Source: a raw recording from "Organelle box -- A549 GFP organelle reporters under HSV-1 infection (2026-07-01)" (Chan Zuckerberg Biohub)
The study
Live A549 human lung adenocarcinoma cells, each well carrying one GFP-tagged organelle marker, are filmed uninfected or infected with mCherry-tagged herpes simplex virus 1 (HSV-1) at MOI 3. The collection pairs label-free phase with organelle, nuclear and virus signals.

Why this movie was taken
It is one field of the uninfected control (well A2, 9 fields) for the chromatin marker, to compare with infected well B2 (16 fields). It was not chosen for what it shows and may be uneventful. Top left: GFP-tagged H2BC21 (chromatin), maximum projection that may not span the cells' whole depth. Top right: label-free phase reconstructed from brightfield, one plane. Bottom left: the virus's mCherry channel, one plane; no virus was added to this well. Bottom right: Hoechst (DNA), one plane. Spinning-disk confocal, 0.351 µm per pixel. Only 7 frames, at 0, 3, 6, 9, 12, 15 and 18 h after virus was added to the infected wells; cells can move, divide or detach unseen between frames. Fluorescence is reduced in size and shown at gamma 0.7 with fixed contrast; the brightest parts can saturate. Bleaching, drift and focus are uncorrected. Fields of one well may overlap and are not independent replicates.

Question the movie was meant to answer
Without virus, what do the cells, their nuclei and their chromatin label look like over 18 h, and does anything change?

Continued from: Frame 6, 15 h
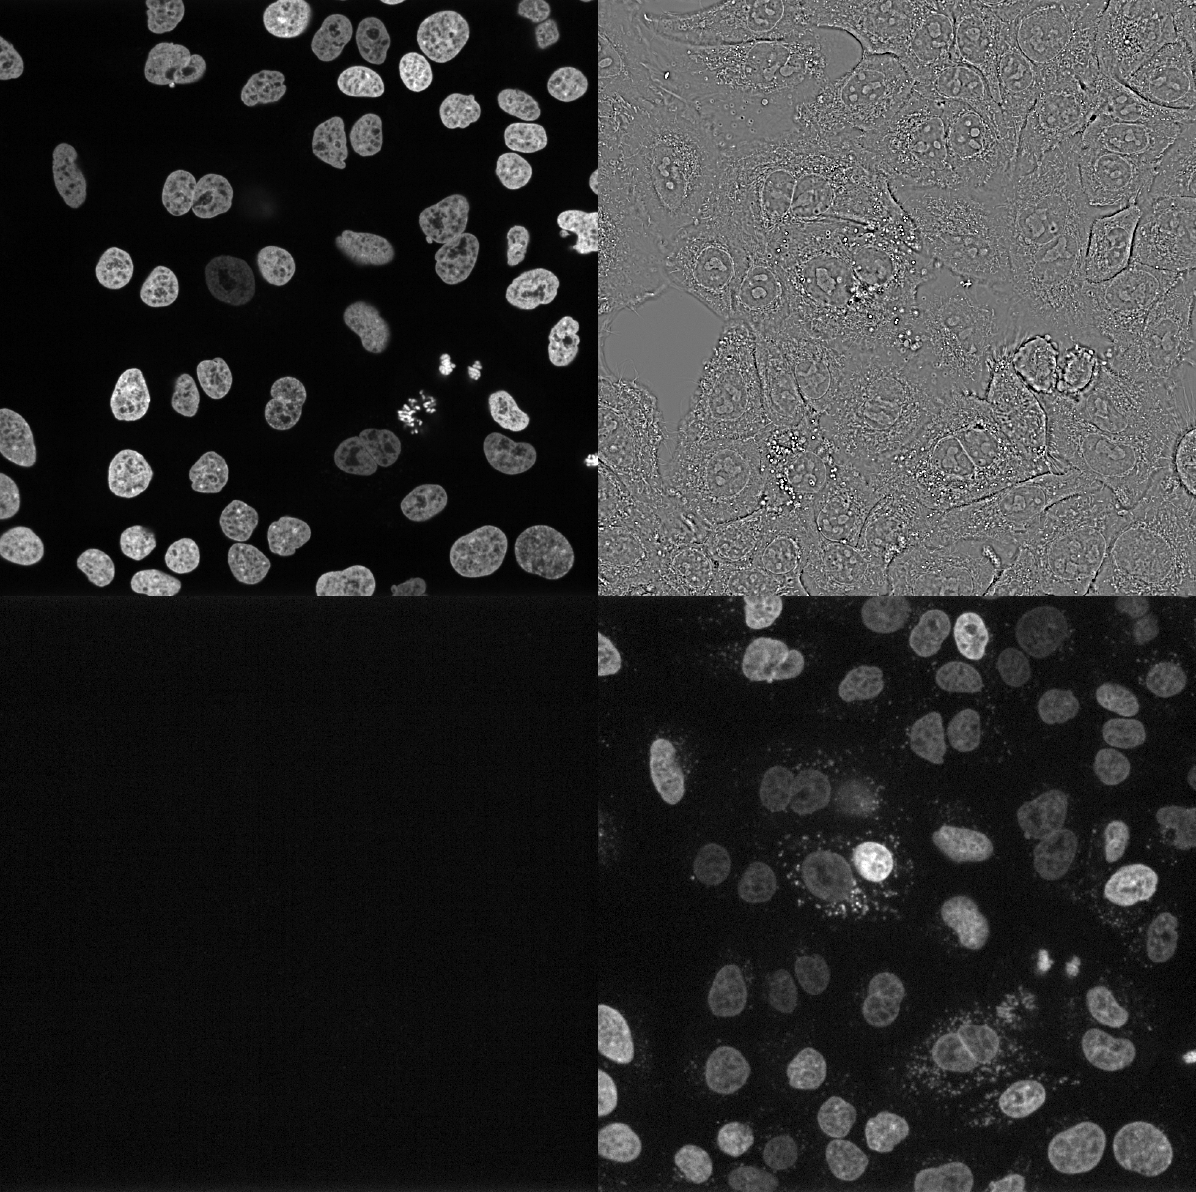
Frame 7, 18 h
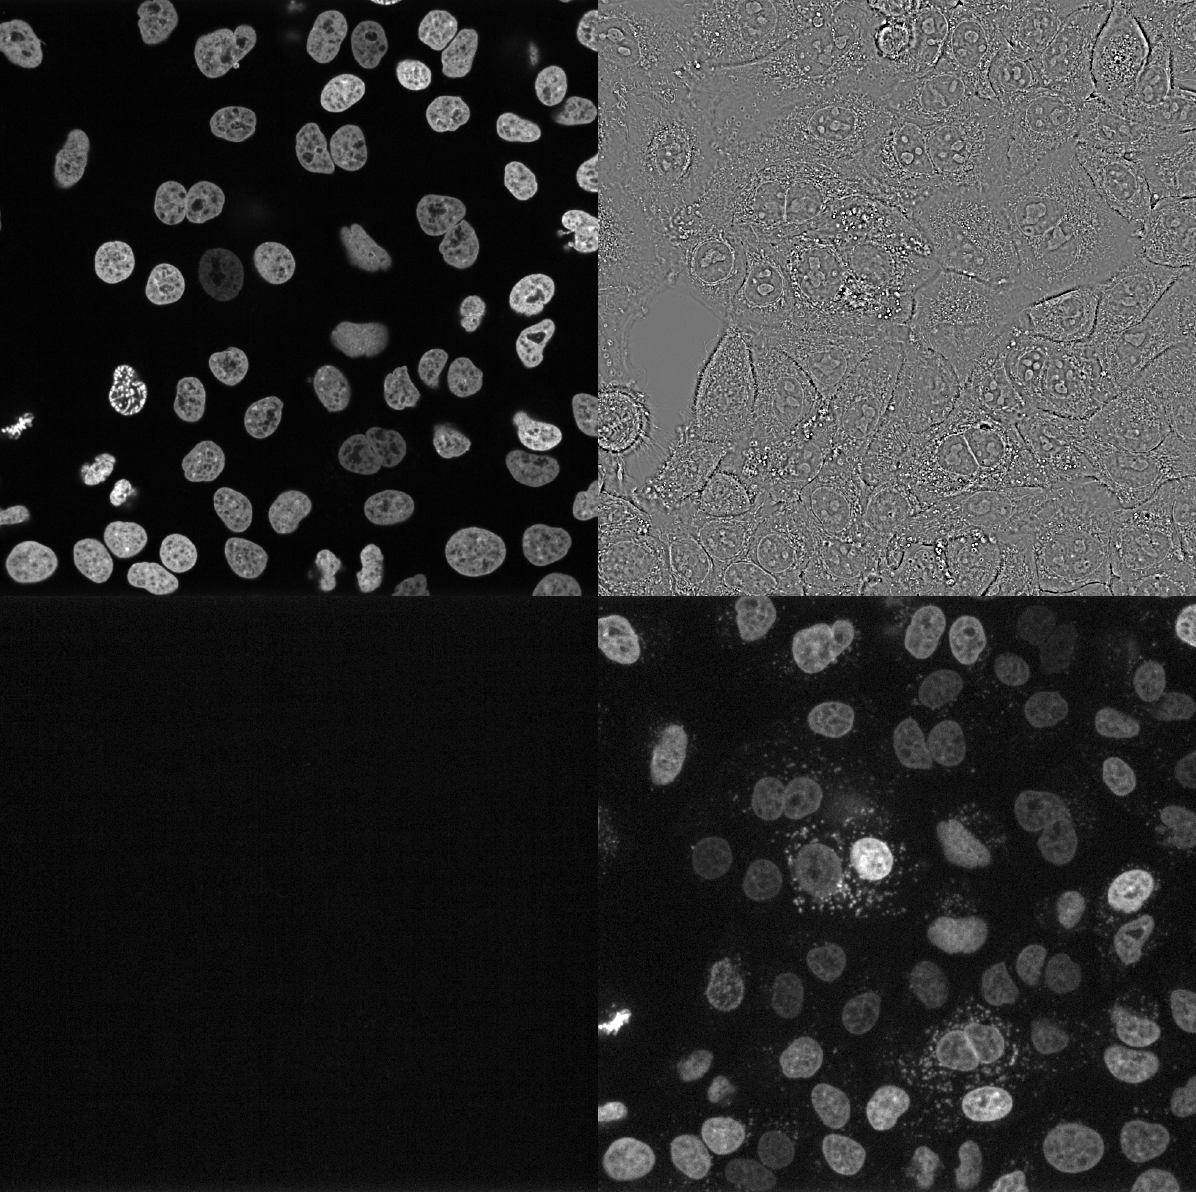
The uninfected culture is still dividing, with cells in prophase, metaphase and just past division. The telophase pair right of centre has decondensed into two interphase nuclei, and the neighbouring prometaphase cell probably gave the two crumpled nuclei flanking its old position. Below centre, the two touching lobes have separated into a matched pair of nuclei, supporting a division there before 15 h. At left, one nucleus is now in prophase: H2B resolves into condensed threads still held within a nuclear outline, while the cell has drawn in its margins but not yet rounded up. The Hoechst-bright left-edge nucleus has become a metaphase plate in a rounded cell on retraction fibres. New compact or crumpled pairs at lower left and the bottom edge, and a matching Hoechst-dim pair at the top, probably completed mitosis within these 3 h.

The cells also crowd and spread, leaving bare substrate over only about 2% of the field. The faded central nucleus persists as a haze, so its fate remains open.

The mCherry channel stays empty. Without virus, the large chromatin changes come mainly from mitosis; interphase chromatin keeps filling nuclei around nucleolar holes, with no widespread collapse to the rim.

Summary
These uninfected A549 cells proliferated throughout the movie. H2BC21-GFP and Hoechst together follow chromatin through condensation, segregation and decondensation. The field held about 40 nuclei at 0 h and about 70 at 18 h, probably mainly through division, though cells also crossed the edges. Total H2B signal rose in step, about 1.75-fold, so new tagged histone kept pace with new nuclei.

A mitotic cell at 0 h had probably left two crumpled daughter nuclei by 3 h. Anaphase at the top edge (3 h) gave two re-forming nuclei at 6 h, and a telophase pair (6 h) became textured nuclei with nucleolar holes at 9 h. Mitosis peaked at 12 h, with about seven cells in or just past it, and continued at 15 h. At 18 h one nucleus was in prophase and one cell in metaphase. Several other divisions fell wholly between frames and are inferred from matched daughter pairs.

The cells also moved and spread, and bare substrate shrank from about 29% to 2% of the field. Early suspicions of dying central cells remain unproven: one small nucleus enlarged, while the other enlarged and then faded to a haze.

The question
Yes, the culture changes, mainly by dividing and crowding. Every frame shows mostly flat, attached cells whose interphase chromatin fills the nucleus around nucleolar holes, with no widespread move to the rim. Large chromatin changes are mitotic and reversible, as 6 to 9 h and 15 to 18 h show. Some nuclei are lobed, paired or crumpled without virus, so these shapes alone cannot mark infection. The mCherry channel stays essentially empty.

Two other fields of this well also gained nuclei and kept chromatin off the rim. In one field of infected well B2, by contrast, mCherry appeared by 6 h, nuclear number did not rise, and many nuclei had rim-shifted chromatin by 12 h. Individual fates are only partly answered: 3 h gaps hide most divisions, deaths and movements. A few fields cannot set well-wide rates.

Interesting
1. The touching lower-centre pair stays together for 18 h, with dim H2B and abundant Hoechst-positive cytoplasmic dots. A dim central nucleus with similar dots also shows no division. H2B in both drifts down instead of doubling, so they may be slow-cycling or senescent, lysosome-rich cells, one binucleate. The persistence is clear; the cause is a guess. EdU, p21, LysoTracker and a membrane marker would test it.

2. Hoechst per nucleus roughly halves over 18 h, whereas H2B changes little. Dye dilution at division probably contributes. The undivided dim central nucleus keeps its Hoechst, which argues against uniform bleaching, yet some undivided nuclei lose much of theirs within 3 h, so uneven efflux is possible (A549 side-population cells carry more transcript for the ABCG2 transporter; PMC2234429). An ABCG2 inhibitor, unexposed fields and fixed-cell DNA measurement would separate these.

3. The dumbbell nucleus (0 to 9 h) probably divided around 12 h into smooth daughters, suggesting that mitotic envelope rebuilding can reset shape. Conversely, lobed nuclei with small satellites persist at the right edge, perhaps reflecting missegregation. Confidence is moderate and low, respectively. Filming every 5 min with lamin and centromere markers would test both.

